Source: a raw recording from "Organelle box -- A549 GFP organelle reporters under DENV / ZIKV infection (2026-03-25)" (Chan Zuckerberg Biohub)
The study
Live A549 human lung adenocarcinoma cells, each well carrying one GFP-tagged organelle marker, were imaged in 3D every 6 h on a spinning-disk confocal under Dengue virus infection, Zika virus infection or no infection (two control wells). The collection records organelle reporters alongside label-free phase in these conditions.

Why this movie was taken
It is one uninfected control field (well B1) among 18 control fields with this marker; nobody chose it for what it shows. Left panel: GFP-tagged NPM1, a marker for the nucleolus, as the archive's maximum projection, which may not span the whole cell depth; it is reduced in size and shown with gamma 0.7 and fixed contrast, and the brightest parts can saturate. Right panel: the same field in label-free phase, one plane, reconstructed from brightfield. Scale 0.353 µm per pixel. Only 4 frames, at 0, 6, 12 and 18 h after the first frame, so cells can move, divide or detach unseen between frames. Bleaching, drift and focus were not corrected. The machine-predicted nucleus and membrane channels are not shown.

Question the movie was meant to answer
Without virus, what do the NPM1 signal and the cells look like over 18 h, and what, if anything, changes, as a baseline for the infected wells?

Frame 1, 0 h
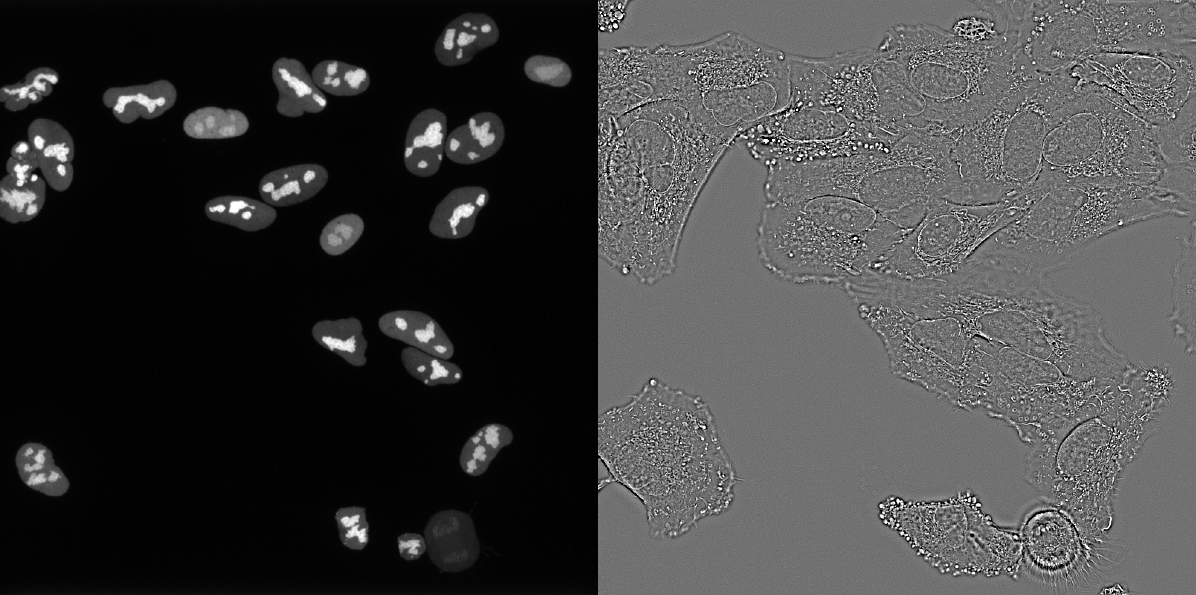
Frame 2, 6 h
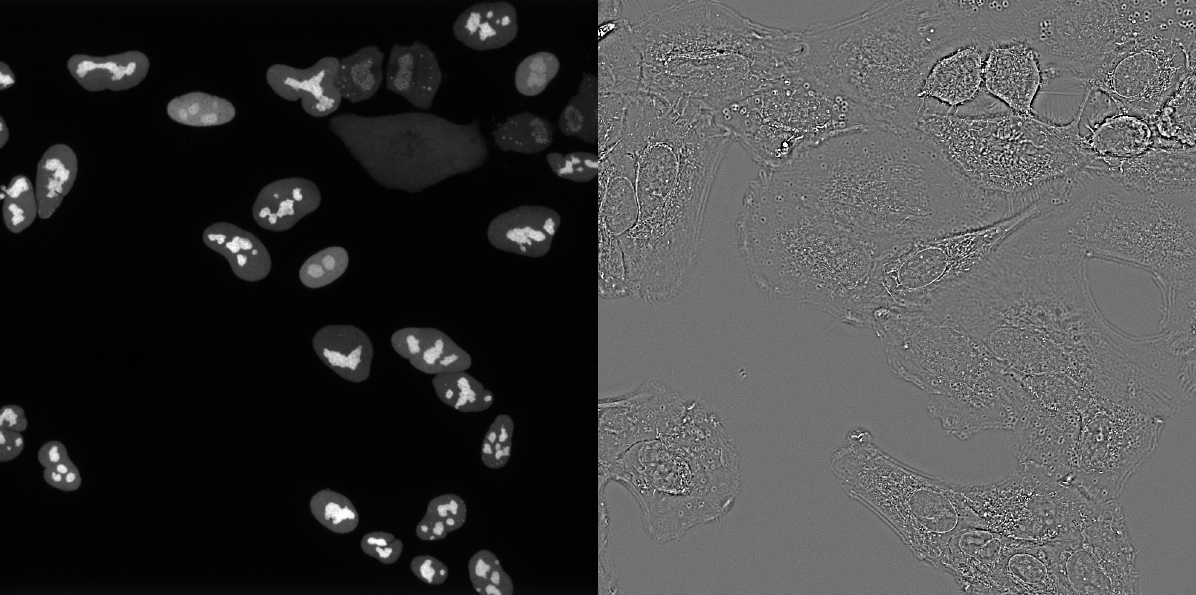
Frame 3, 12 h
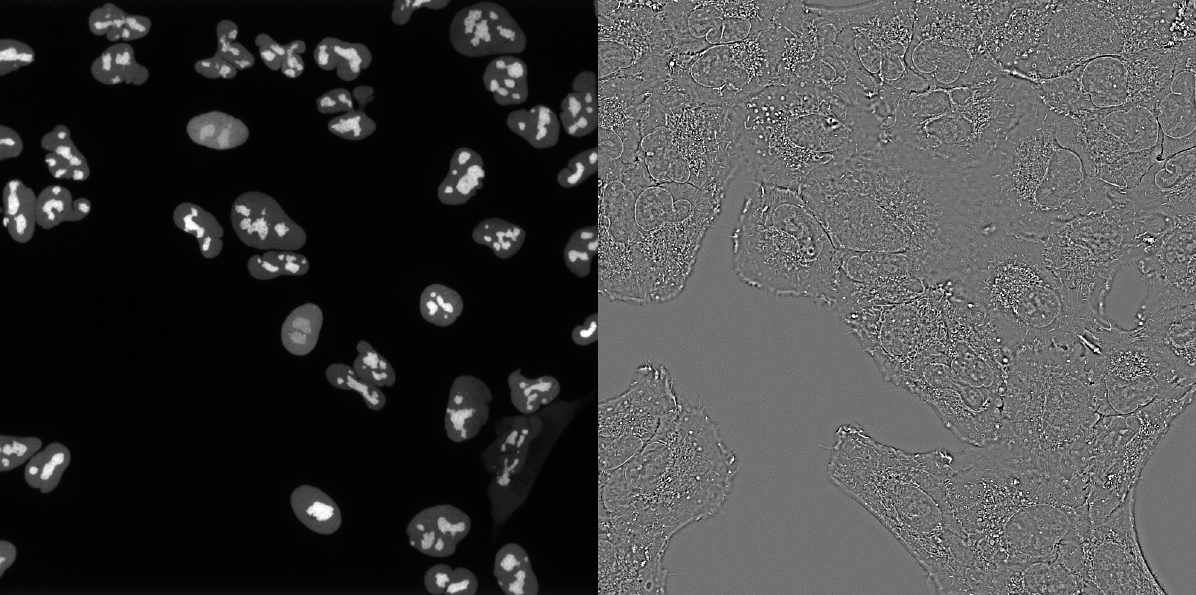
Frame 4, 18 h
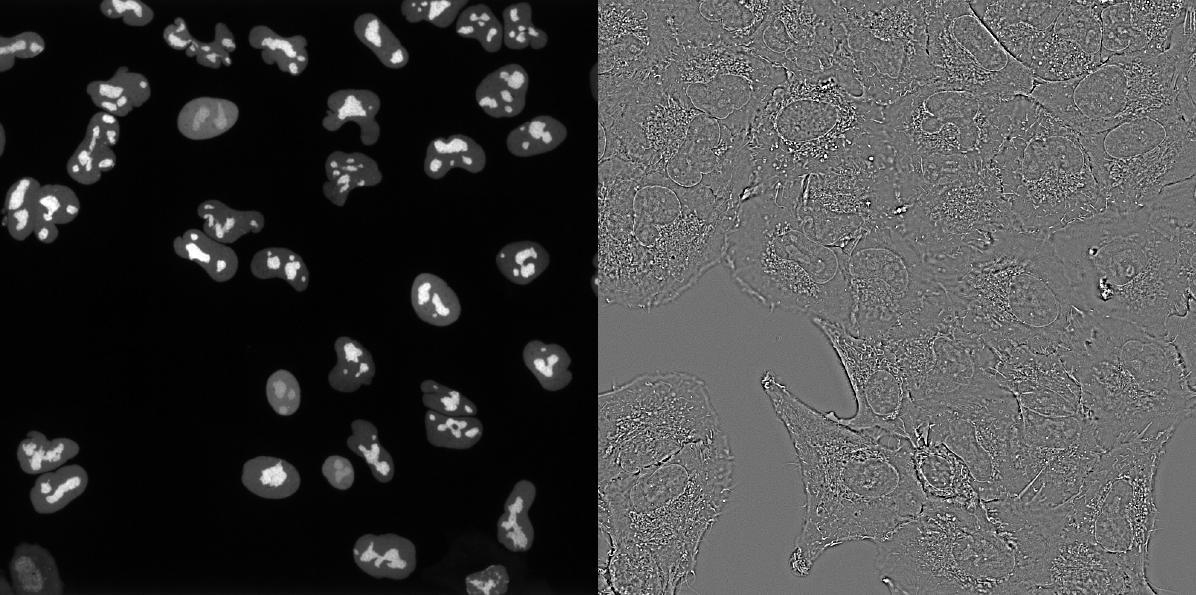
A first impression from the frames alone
Cytoplasmic NPM1 with a retained nuclear outline and dim elongated nucleoli. Seen: the cytoplasm is filled with NPM1, yet the nucleus remains brighter and outlined, and its nucleoli are elongated and dimmer than neighbours' bodies. Established: interphase rupture leaks soluble nuclear protein, and exchange could then drain NPM1 from nucleoli. Inference: this would be spontaneous rupture in an uninfected cell, with the condensate acting as a buffering reservoir that lags behind the leak. Late post-mitotic reimport or early prophase are alternatives. It could be mistaken for a viral effect.

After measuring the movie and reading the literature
One cell's nuclear protein fills its cytoplasm
In one uninfected lung cancer cell a protein normally kept in the nucleus has spread through the cell body while the nucleus and its nucleoli are still visible; a temporary tear in the nuclear wrapping is the likeliest reason, but no test for a tear was possible and unusual cell division could look the same.

No test for a torn envelope could be run: the movie has no lamin, NLS, DNA or mitotic marker and one image every six hours. Rupture below is inference.

Seen: in main frame 3 one flat cell has NPM1 throughout its cytoplasm (grey 14-27 against 2-3 outside), while a lobed nucleus remains with dim nucleoplasm (34-38 against 47-72 elsewhere in the frame) and nucleoli just below the dim end of the range (138 against 144.5 or more). Total GFP is ordinary, so redistribution is likelier than gain or loss. The haze stops at this cell's border, which argues against glare or focus. Projection could not make the haze, but could make a nucleolus seem to lie at the nuclear edge.

Division is the ordinary alternative, since newly divided pairs here also have cytoplasmic NPM1. I compared the target with 9 newly divided cells in 4 movies. Its nucleoplasm is lower than 9 of 9 (36 against 51-66). Seven have a similar nucleus/cytoplasm ratio (2.8-3.2) but weaker nucleoli; two have similar nucleoli but a higher ratio (4.7-4.9). The target has both a low ratio (2.6) and strong nucleoli, in a larger nucleus, and no hazy twin in view. This favours barrier loss in an established nucleus, about 52%.

Several results count against certainty. The ratio depends on where cytoplasm is sampled (about 1.6-4.3). Signal share and bright-pixel count match the mature newly divided pair. Hazy cells of unclear origin in two other movies have low nucleoplasm with strong nucleoli, and if they are sisters the reference range widens. Faint dots are present, and a sister beyond the frame edge is possible. Position suggests an interphase nucleus in frames 1 and 2, but its total GFP changes from 42,300 to 26,600, so identity is insecure. Nucleolar extrusion is suggested by one body, ranked 5th of 729, in a test that also picks haze-free cells.

A close match occurs in 1 of 5 other movies, at a frame edge in uninfected 1_4. Looser look-alikes in the Dengue and Zika fields measure differently. I have no frequency and make no claim about uninfected A549 cells in general.

The record does not mention this. The nearest paper I opened, PMC7529418, reviews spontaneous rupture in osteosarcoma and HeLa cells with an NLS reporter. What may be new is only the nucleolar view of such an event in A549. Practical message: these two uninfected-well cells show that cytoplasmic NPM1 can occur without virus. The first reader's observation holds; its rupture reading is plausible, and its buffering-and-lag reading is untested.

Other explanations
1. Late or abnormal re-import after mitosis, including failed division leaving one lobed nucleus: about 25%. For: haze after division is common; the 1_4 frame 2 pair has cytoplasm 20-23, a similar share of bright signal (0.51-0.52 against 0.46, same threshold) and similar bright-pixel counts (249 and 233 against 248); faint dots; ambiguous hazy cells above. Against: nucleoplasm lower than 9 of 9 newly divided cells; no twin in view.
2. Mitotic entry / first minutes of envelope breakdown: about 15%. For: flat mitotic cells exist here (main frame 2; uninfected 2_1 frame 4). Against: lobed nucleus. Total GFP does not decide: 6 mitotic cells range from 16,000 to 48,000.
3. Nucleolar stress or a dying cell: about 6%. Against: nucleoplasm is depleted, no blebbing seen.
4. Projection, overlap or glare: about 2% for the haze; higher for the edge position of the nucleolus.

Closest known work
Nearest opened: PMC7529418 (review, passages): spontaneous ruptures in cultured osteosarcoma and HeLa cells, about 8% of osteosarcoma cells, seen as escape of an NLS reporter and mostly repaired (citing Vargas 2012). Same: unprovoked leak in cultured cancer cells. Left as possibly new: a nucleolar reporter showing retained nucleoli, in A549, in 1 cell here and 1 close match, without proof of rupture.
PMC3342953 (Vargas 2012): tried, not available.
PMC8928808 (opened, passages): A549 lamin-B dilution at curved nuclear poles, linked to rupture; no NPM1 leak in the passages read.
PMC13761373 (opened, passages): blebs then rupture in mouse fibroblasts, NLS-GFP.
PMC12669966 (opened, one methods passage): NLS-GFP rupture.
PMC4962089, PMC12715200, PMC11123513: abstracts only.
Searches 22-24, 28-30, 34, 35, 39 gave no NPM1 leak with retained nucleoli after rupture; they cover titles and abstracts of open papers only.

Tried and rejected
- First automatic mask of the target selected background (349,861 px); replaced by a hand polygon.
- Multi-Otsu classes mixed cytoplasm with edges. Automatic haze count mostly found halos between nuclei. Neither used.
- Nucleolar share: my first submission compared 0.46 with 0.52-0.76 in neighbours, but the cut-offs differ (65 smoothed against 95). Withdrawn; only the same-threshold comparison in a check is kept, and it does not separate the target from the mature newly divided pair.
- Total GFP as DNA content: too variable.
- Rim test for extrusion: not specific.
- Tracking to frame 4: ambiguous. Faint-haze cell in main frame 4: ratio 12.9, nucleoplasm 59; recovery or late re-import, not counted.
- 1_4 frame 4 joined cells: ratio 4.4-5.8, possibly sisters; not counted.

